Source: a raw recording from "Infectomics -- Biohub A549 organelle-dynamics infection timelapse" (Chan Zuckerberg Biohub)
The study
Live A549 human lung adenocarcinoma cells carrying fluorescent reporters are filmed in 3D on Mantis, a correlative label-free and light-sheet microscope, to follow organelles with and without Zika or dengue virus. The movies listed with this marker are uninfected control (well B1) and dengue virus at MOI 5 (well B2), nine fields each.

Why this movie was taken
It is one field of the uninfected control, well B1, with no virus or vehicle added, for comparison with infected wells. Top panel: fluorescence, green = H2B (nucleus), magenta = CAAX (plasma membrane). Bottom panel: label-free phase of the same field, one plane. There are 44 frames, 28.1 min apart, from 4 h to 24.13 h after the other wells were infected (taking the archive's hours post perturbation as the first frame); 0.182 µm per pixel. Fluorescence is a projection that may not span the cells' whole depth, shown at fixed contrast with gamma 0.7; the brightest parts can saturate. Bleaching, drift and focus are not corrected. No channel reports infection. Fields of one well can overlap. The field was not chosen for what it shows and may be uneventful.

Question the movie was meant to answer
How do the nuclei, plasma membranes and phase appearance of uninfected A549 cells behave over about 20 h, as a baseline for infected wells?

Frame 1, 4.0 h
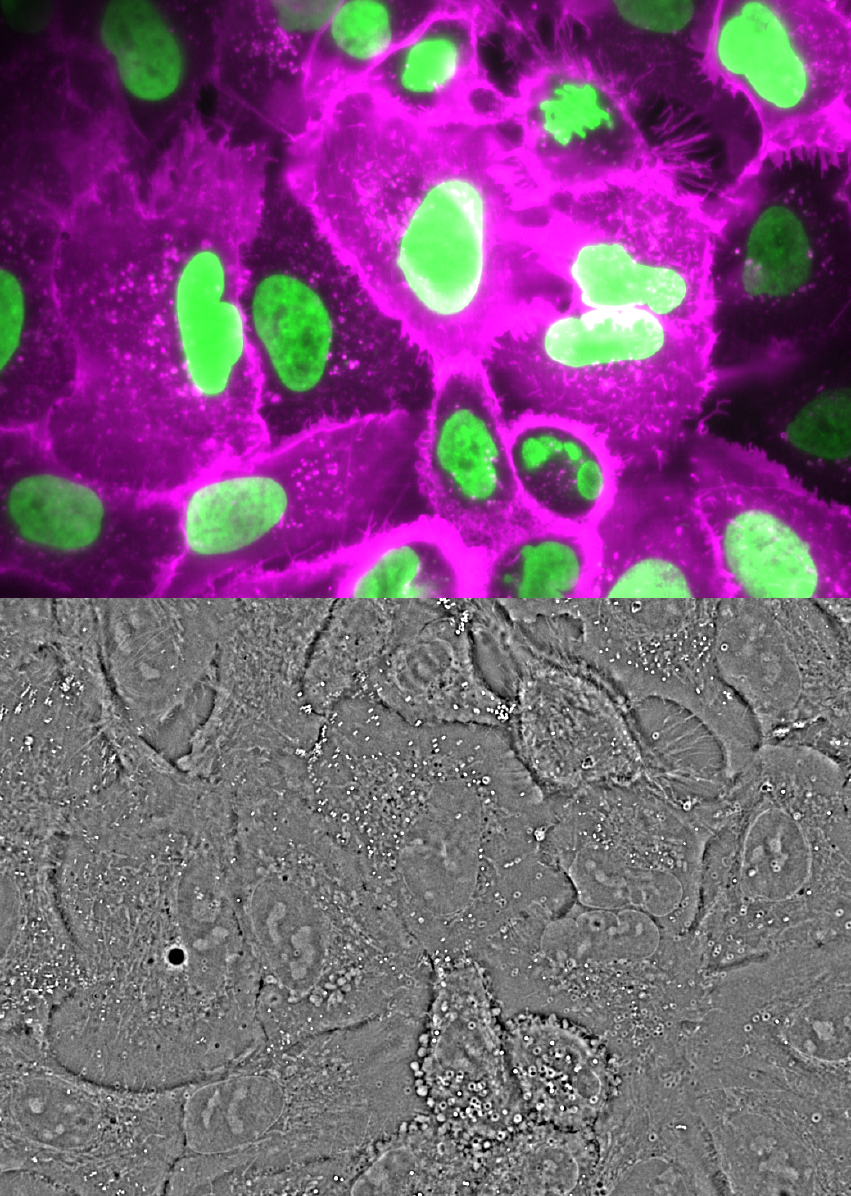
These are A549 cells, a lung adenocarcinoma line of alveolar type II-like origin, growing as a crowded adherent sheet. H2B packs into nucleosomes, so it reports chromatin shape through interphase, mitosis and death. CAAX is a lipid-anchor motif that holds its reporter at the plasma membrane, and it outlines ruffles, cell contacts and fine protrusions. Its scattered puncta are probably endosomes or other internal membranes. Phase adds unlabelled nucleoli, granules and cell margins. With no virus added, this field tests how much division, migration and death the cells show on their own.

Most cells are spread and in interphase, with smooth oval nuclei and clear nucleoli in phase. Brightness differs greatly between neighbours, most likely reflecting reporter expression. One cell near the top is in mitosis, probably prometaphase: its H2B forms a ragged condensed mass, its phase image lacks a clear nuclear outline, and membrane fibres beside it may be retraction fibres. Two bright, closely apposed nuclei could belong to a binucleate cell or to neighbours.

Lower down, a compact cell holds several separate chromatin bodies around a dark interior, with vesicles or blebs at its margin. This could be apoptosis or micronucleation after a faulty mitosis; later frames may decide. Either way, dengue is not needed to produce it.

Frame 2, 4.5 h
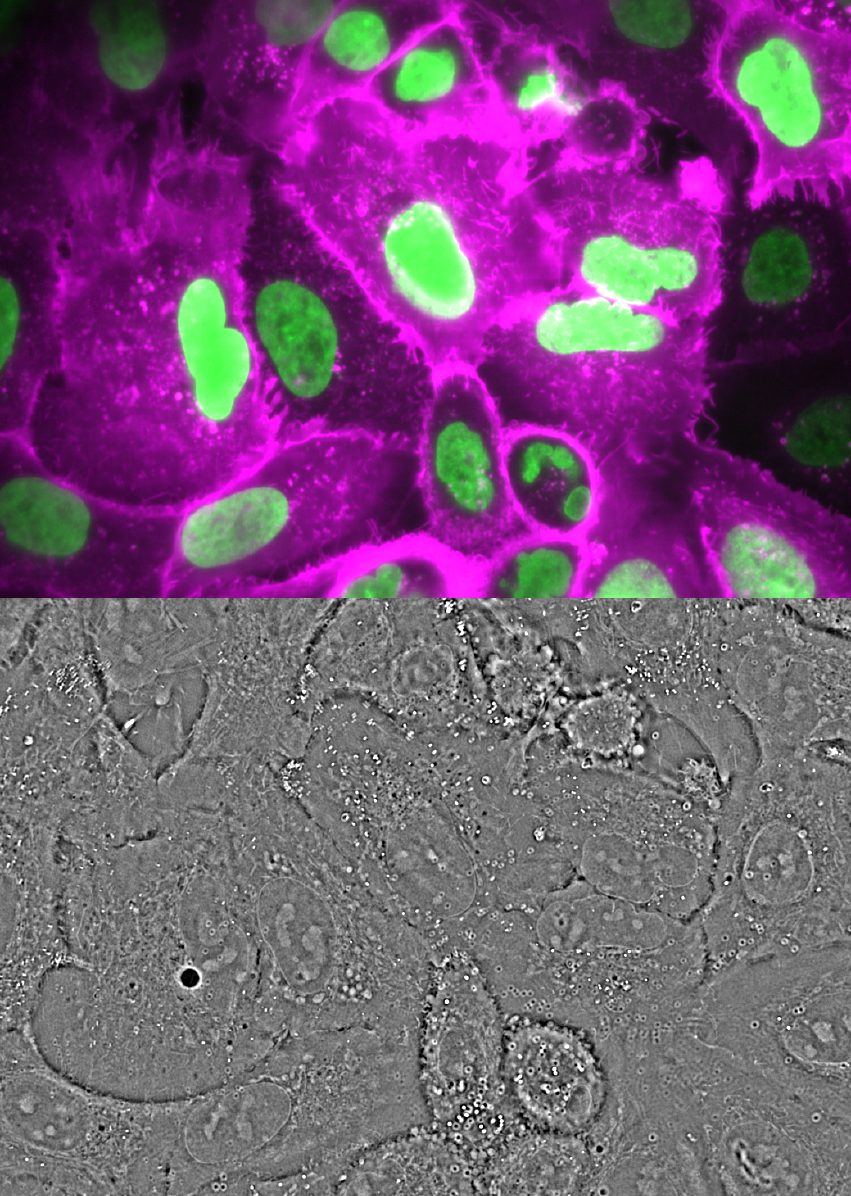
The mitotic cell near the top is probably dividing. Where one large cell held a ragged chromatin mass, phase now shows two rounded, granular bodies side by side, and CAAX outlines at least one as a separate small cell. Anaphase and furrow ingression can fit within 28 minutes, so they probably fell between frames. Compact H2B is clear in only one body, and a tail of H2B runs from it toward the other, as lagging or stretched chromatin would. The sister chromatin may lie outside the projection, and unequal segregation remains possible until both nuclei re-form. The nearby fan of membrane fibres has largely gone, and a compact, ruffled membrane mass sits near its far end, perhaps a collapsed adhesion or protrusion.

The two apposed nuclei now look more like neighbours than one binucleate cell, because CAAX and a phase margin both run between them.

The cell with separate chromatin bodies has rearranged them into an arc plus one detached body, but its outline is intact and its H2B no more condensed. That weakens rapid apoptosis without excluding it.

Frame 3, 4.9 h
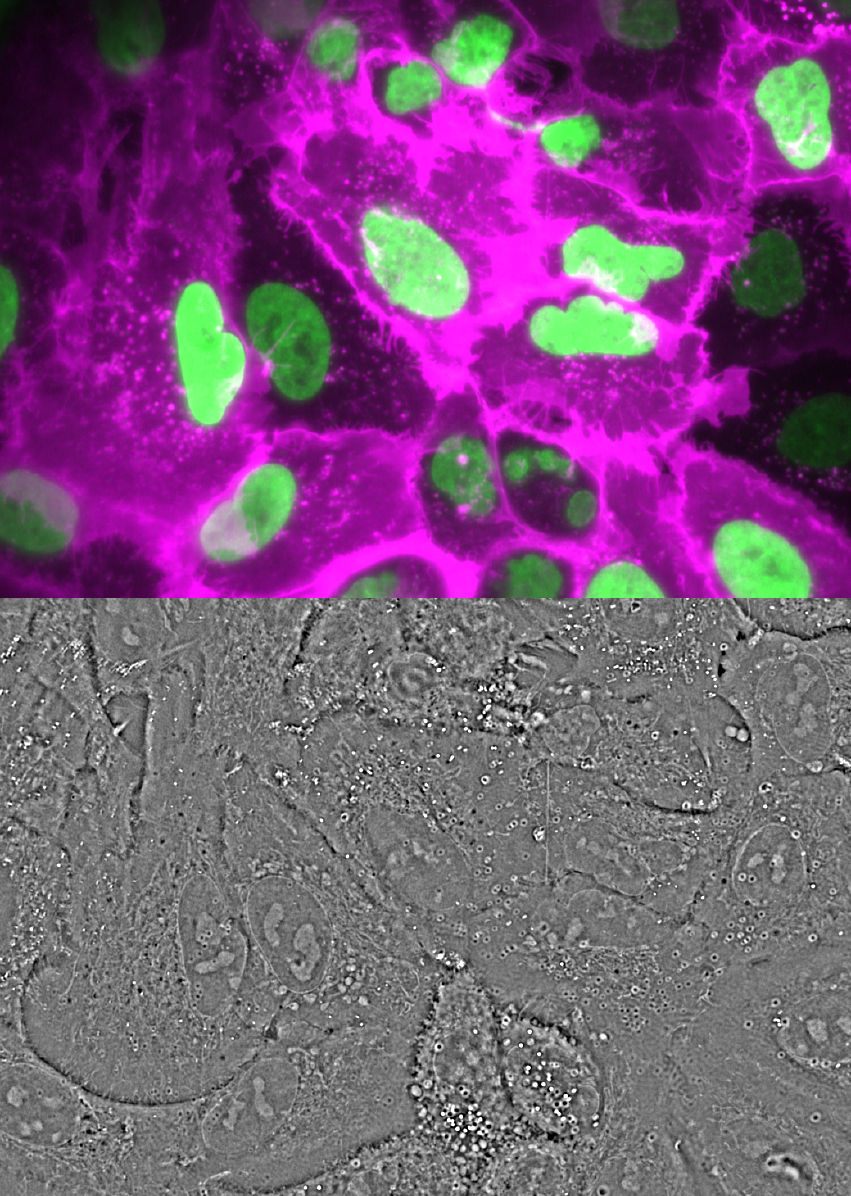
The mitosis near the top has separated its chromatin into two masses, but they are still joined by a chromatin bridge. Two compact, bright nuclei lie where the rounded pair sat, and the thin thread between them carries H2B as well as CAAX, widening into a denser stretch along its length. An ordinary intercellular bridge would carry membrane and midbody but no H2B, so sister DNA has probably failed to come apart and been stretched across the cleavage plane. In other mammalian cells, chromatin trapped there delays abscission through an Aurora B-dependent checkpoint (PMC8699595). Both daughters have largely lost their rounded, granular phase outlines, as expected on mitotic exit, so mitotic death is unlikely; how equally the chromatin was shared is still open.

The cell with separate chromatin bodies keeps smooth, uncondensed lobes and a detached body, and its outline fits more closely against its neighbour. That favours a lobed or micronucleated nucleus over apoptosis, although its phase-bright granules persist.

Across the sheet, short surface protrusions give way to broad, jagged CAAX-rich areas. Thin lamellae of neighbours probably overlap there, but a change in sampled depth could exaggerate the remodelling.

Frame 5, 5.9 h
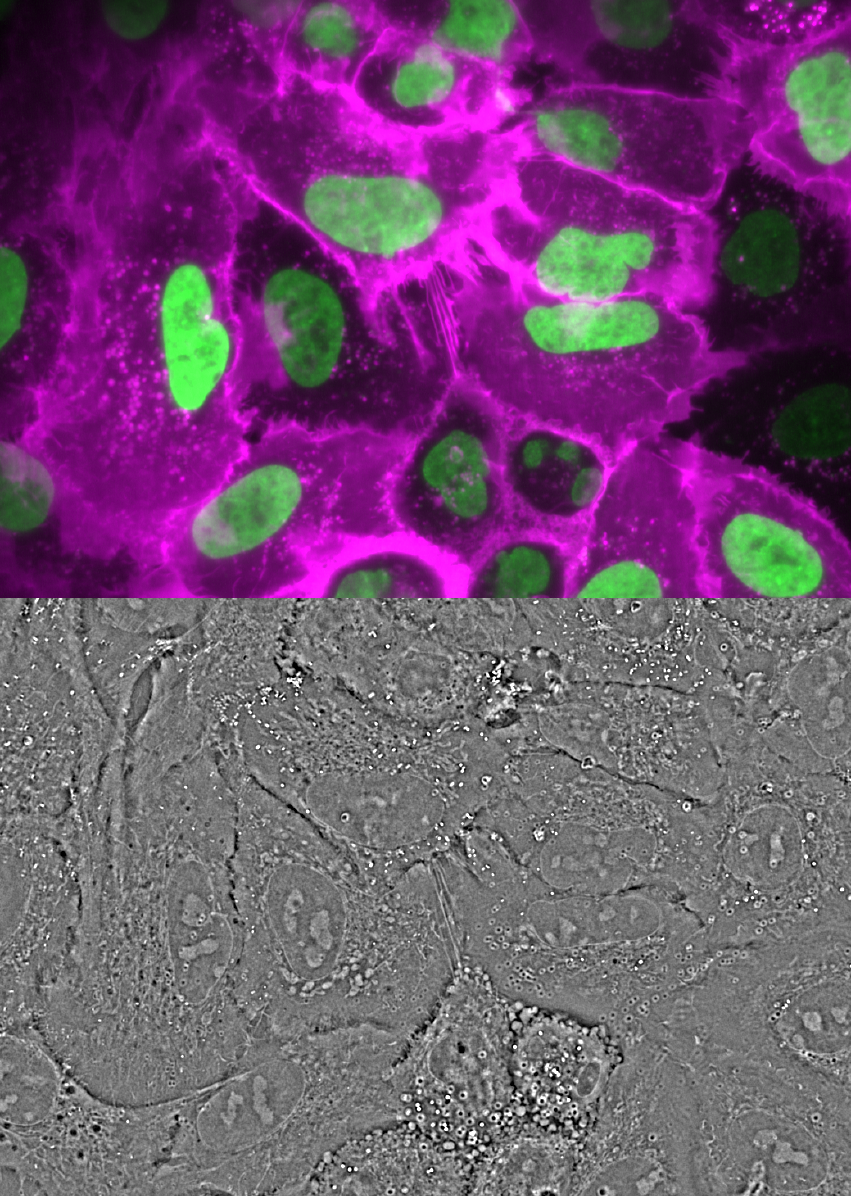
A spread cell in the middle of the sheet has pulled its rear edge away from its neighbours. Its nucleus moves away from the granular pair and turns to lie crosswise, mostly between 5.4 and 5.9 h. CAAX and phase now both show a bundle of taut, straight fibres from its trailing edge to one of that pair. These are probably retraction fibres, left where actomyosin contraction withdrew the cell body faster than its adhesions released.

The chromatin bridge between the two daughter nuclei persists, thinner but with a dense bead of H2B along it. Each nucleus is drawn to a point where the bridge leaves it, as a nucleus under tension would be. The lower daughter nucleus nevertheless becomes larger, flatter and dimmer, consistent with chromatin decondensing in early G1. The daughters are thus leaving mitosis with their DNA still linked.

The lower of the two apposed nuclei loses its scalloped margin, suggesting that local membrane or cytoskeletal pressure had eased.

The cell with separate chromatin bodies has shrunk and rounded again, with more prominent vesicles or blebs in phase. This undercuts the earlier lean against apoptosis; its H2B remains uncondensed, so stress or slow degeneration is also possible.

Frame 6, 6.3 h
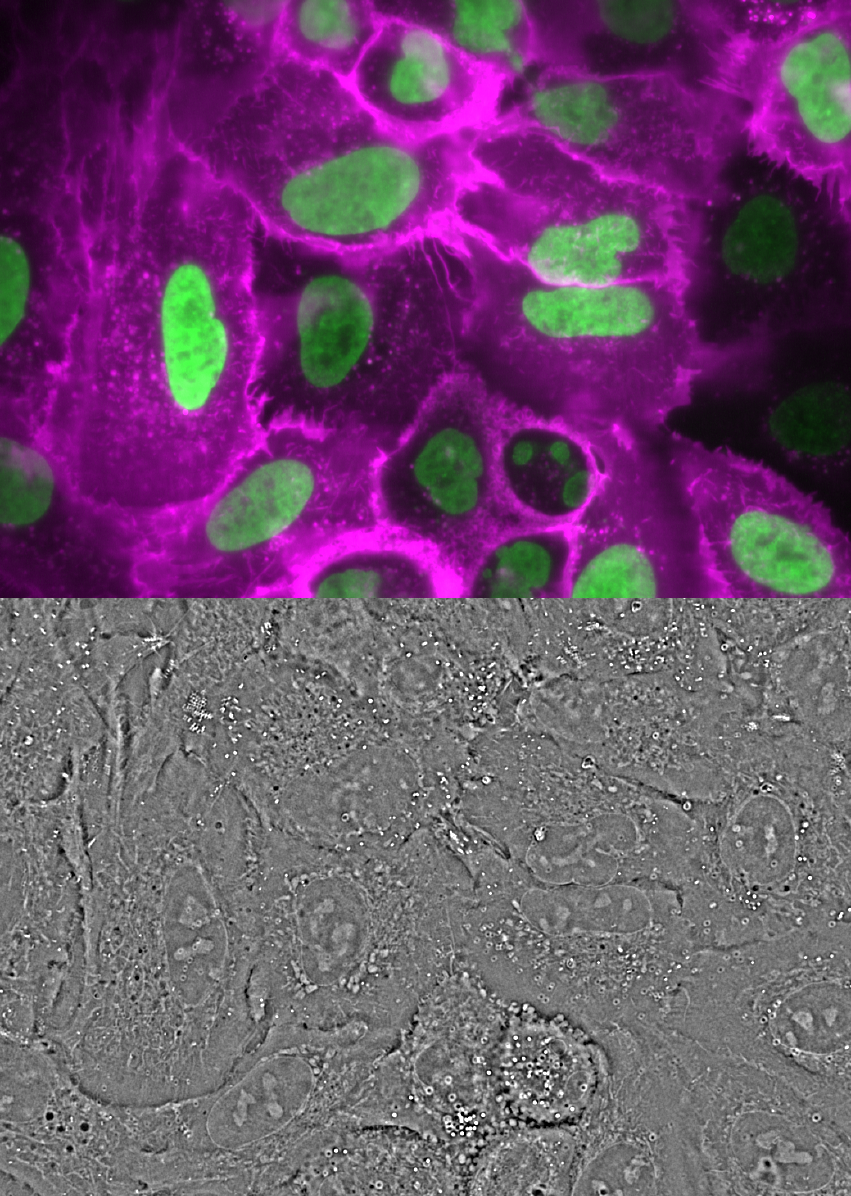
The migrating cell in the middle of the sheet has let go of most of its trailing attachments. At 5.9 h its rear fibres were a straight, taut bundle; now only a few remain, several curved and slack, with one faint CAAX strand still running toward the granular pair. Its nucleus has moved further from that pair and tilted. The CAAX edge behind it is smoother and bowed, as a contractile rear margin would be once adhesions release. This supports the retraction-fibre reading, and the slack suggests the fibres lost tension by detaching or breaking.

The daughters near the top remain linked. The dense bead on their chromatin bridge now lies close to the upper nucleus, with a fine H2B strand continuing to the lower one.

The cell with separate chromatin bodies has become rounder, with a sharper phase rim around its packed granules. Its three smooth H2B bodies keep their arrangement and have not condensed. Rounding without chromatin collapse fits stress or slow degeneration of a micronucleated cell better than classical apoptosis, but death is not established. Its granular neighbour stays spread, with an intact nucleus.

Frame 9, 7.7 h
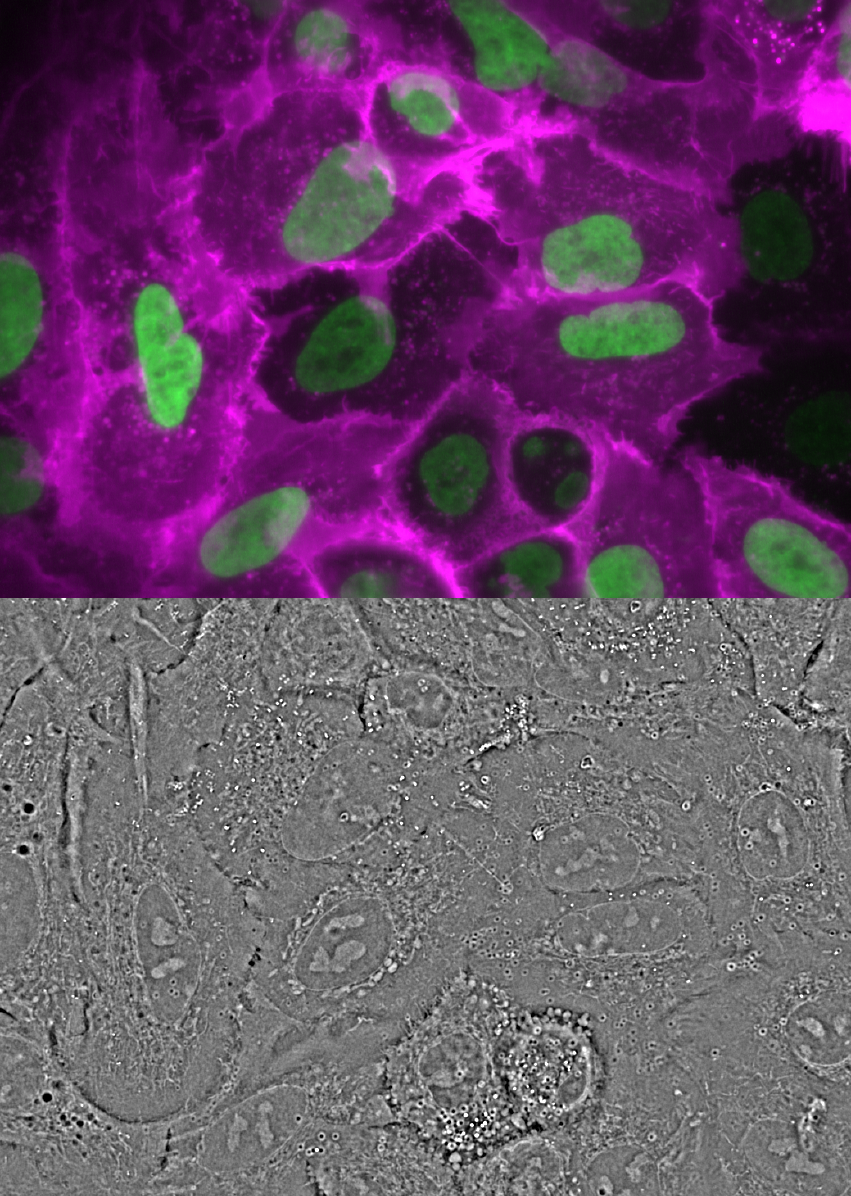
The division near the top is being undone: the two daughter nuclei, still joined by chromatin, draw together until they touch. Their centres were about 24 µm apart at 4.9 h. The H2B bridge shortens to a knot by 7.3 h, and by 7.7 h the nuclei abut with no CAAX boundary resolved between them. This is most likely furrow regression, leaving one binucleate cell. In other cells, chromatin bridges that are not resolved can end in cytokinesis failure (PMC8160109).

The migrating cell keeps remodelling its rear attachments. Its remaining fibres no longer run toward the granular pair. By 6.8 h they extend toward the upper of the two apposed cells, by 7.3 h they span the gap to it, and by 7.7 h one thin strand stands out beside a smoother margin. The fibres probably swung around or were replaced as cell edges moved. The cell's nucleus turns to a steeper angle, mostly after 7.3 h.

The two apposed nuclei separate, with a CAAX boundary between them, supporting separate neighbours. The upper one loses its deep notch and rounds up, probably as local constraint eases.

The cell with separate chromatin bodies now shows two clear H2B bodies; a third is small and faint. Without condensation or fragmentation, death remains unproven.

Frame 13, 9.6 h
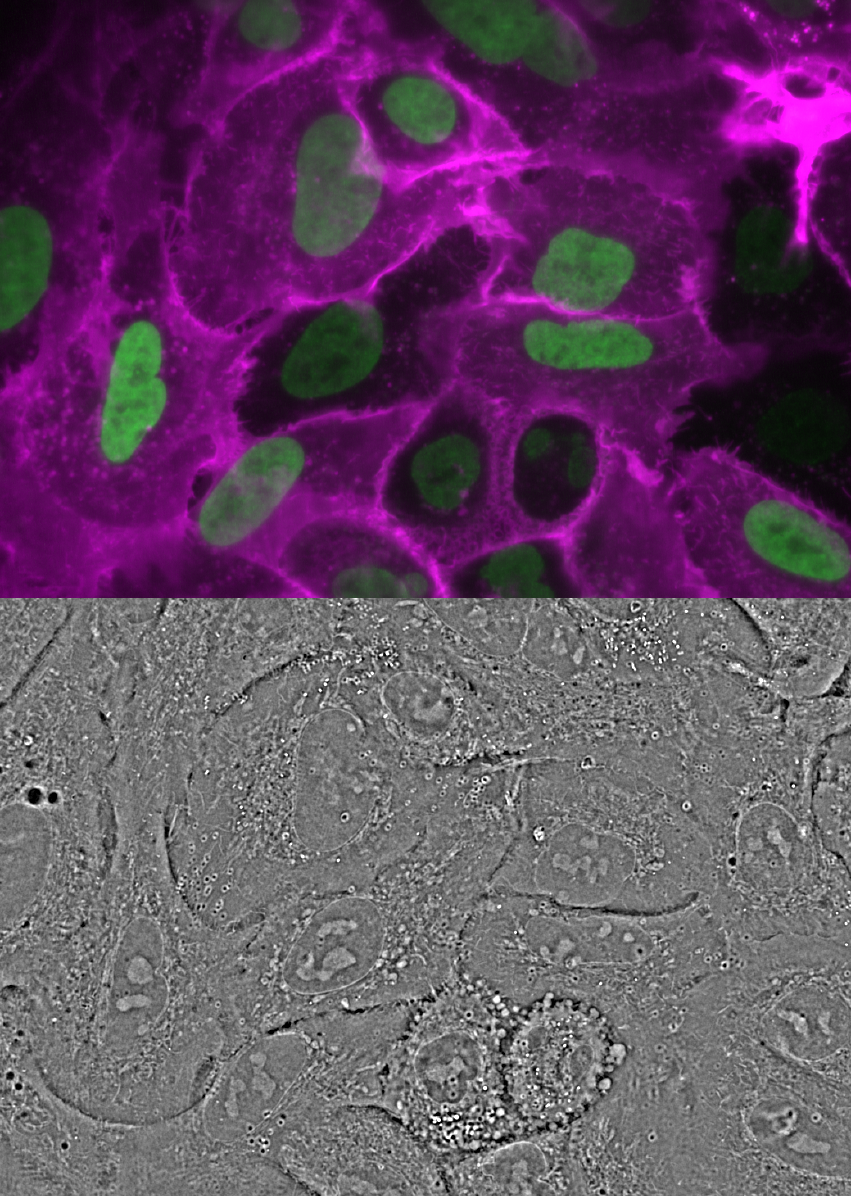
The sheet keeps rearranging by adhesion and local pulling, with no new division visible. The migrating cell, a large cell lying beside a smaller, rounder-nucleated neighbour, has formed a smooth, convex margin, evident in CAAX and as a phase arc from 8.2 h. At 9.1-9.6 h, membrane threads span small gaps between it and the upper apposed cell, probably contacts stretched as the two edges separate. Its nucleus turns upright and, by 9.6 h, carries a shallow dent where a CAAX-rich contact lies against it, suggesting slight local compression. The smaller neighbour's nucleus loses its notch and becomes larger and smoother, consistent with spreading.

The two sister nuclei from the early mitosis stay pressed together inside one CAAX outline, separated in phase by a single bright line, probably their apposed envelopes. They have not moved apart again, which supports failed cytokinesis.

At the field edge, the strongly CAAX-labelled cell or membrane mass extends a long process toward the dim cell below, mostly after 8.2 h. This could be protrusion or a pulled tether; saturation hides its structure.

The cell with separate chromatin bodies bears larger surface blebs or vesicles, while its H2B stays uncondensed; its dimming matches the field-wide fading and is not specific to it.

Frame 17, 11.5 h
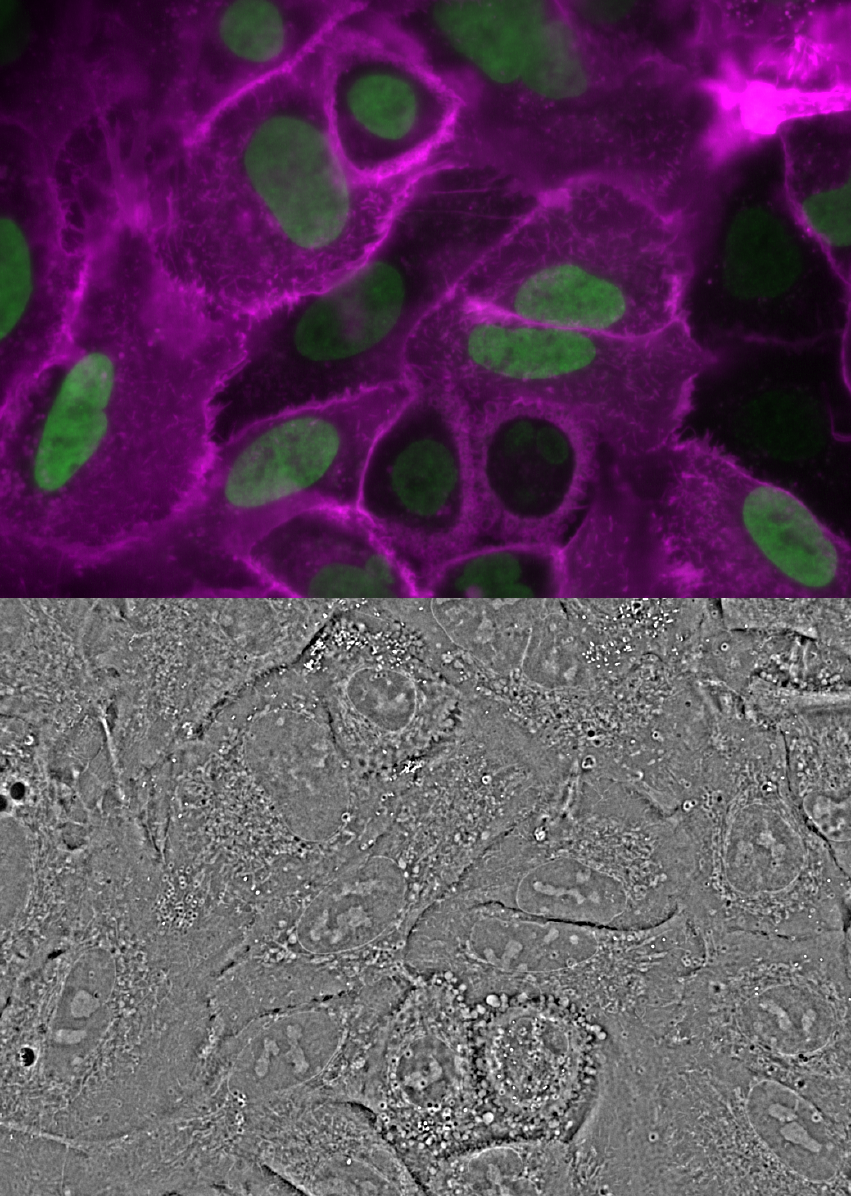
The large migrating cell pulls away from the upper of the two apposed cells. At 10.1 h several CAAX threads bridge them; by 10.6 h few remain, and by 11.5 h only faint strands do. Contractile edges are probably stretching and breaking residual adhesions. The opening is not bare substrate: phase shows the weakly labelled cell's granular cytoplasm there. As the contact with its round-nucleated neighbour shifts, the large cell's nucleus loses its shallow dent, consistent with a small, reversible deformation.

The upper apposed nucleus flattens into a smooth oval alongside its neighbour, mostly from 10.1 to 11.0 h, with a sharp CAAX boundary between them. Both cells probably share the mechanical constraint of that contact.

The sister nuclei of the failed division remain in contact, with no CAAX line between them.

The long process at the field edge withdraws by 10.6 h, so it was not a lasting connection.

The cell with separate chromatin bodies brings its two clearest bodies together, one with a rim-like H2B outline, without condensing. That fits an abnormal, multilobed or micronucleated nucleus; degeneration is not excluded, and death remains unproven.

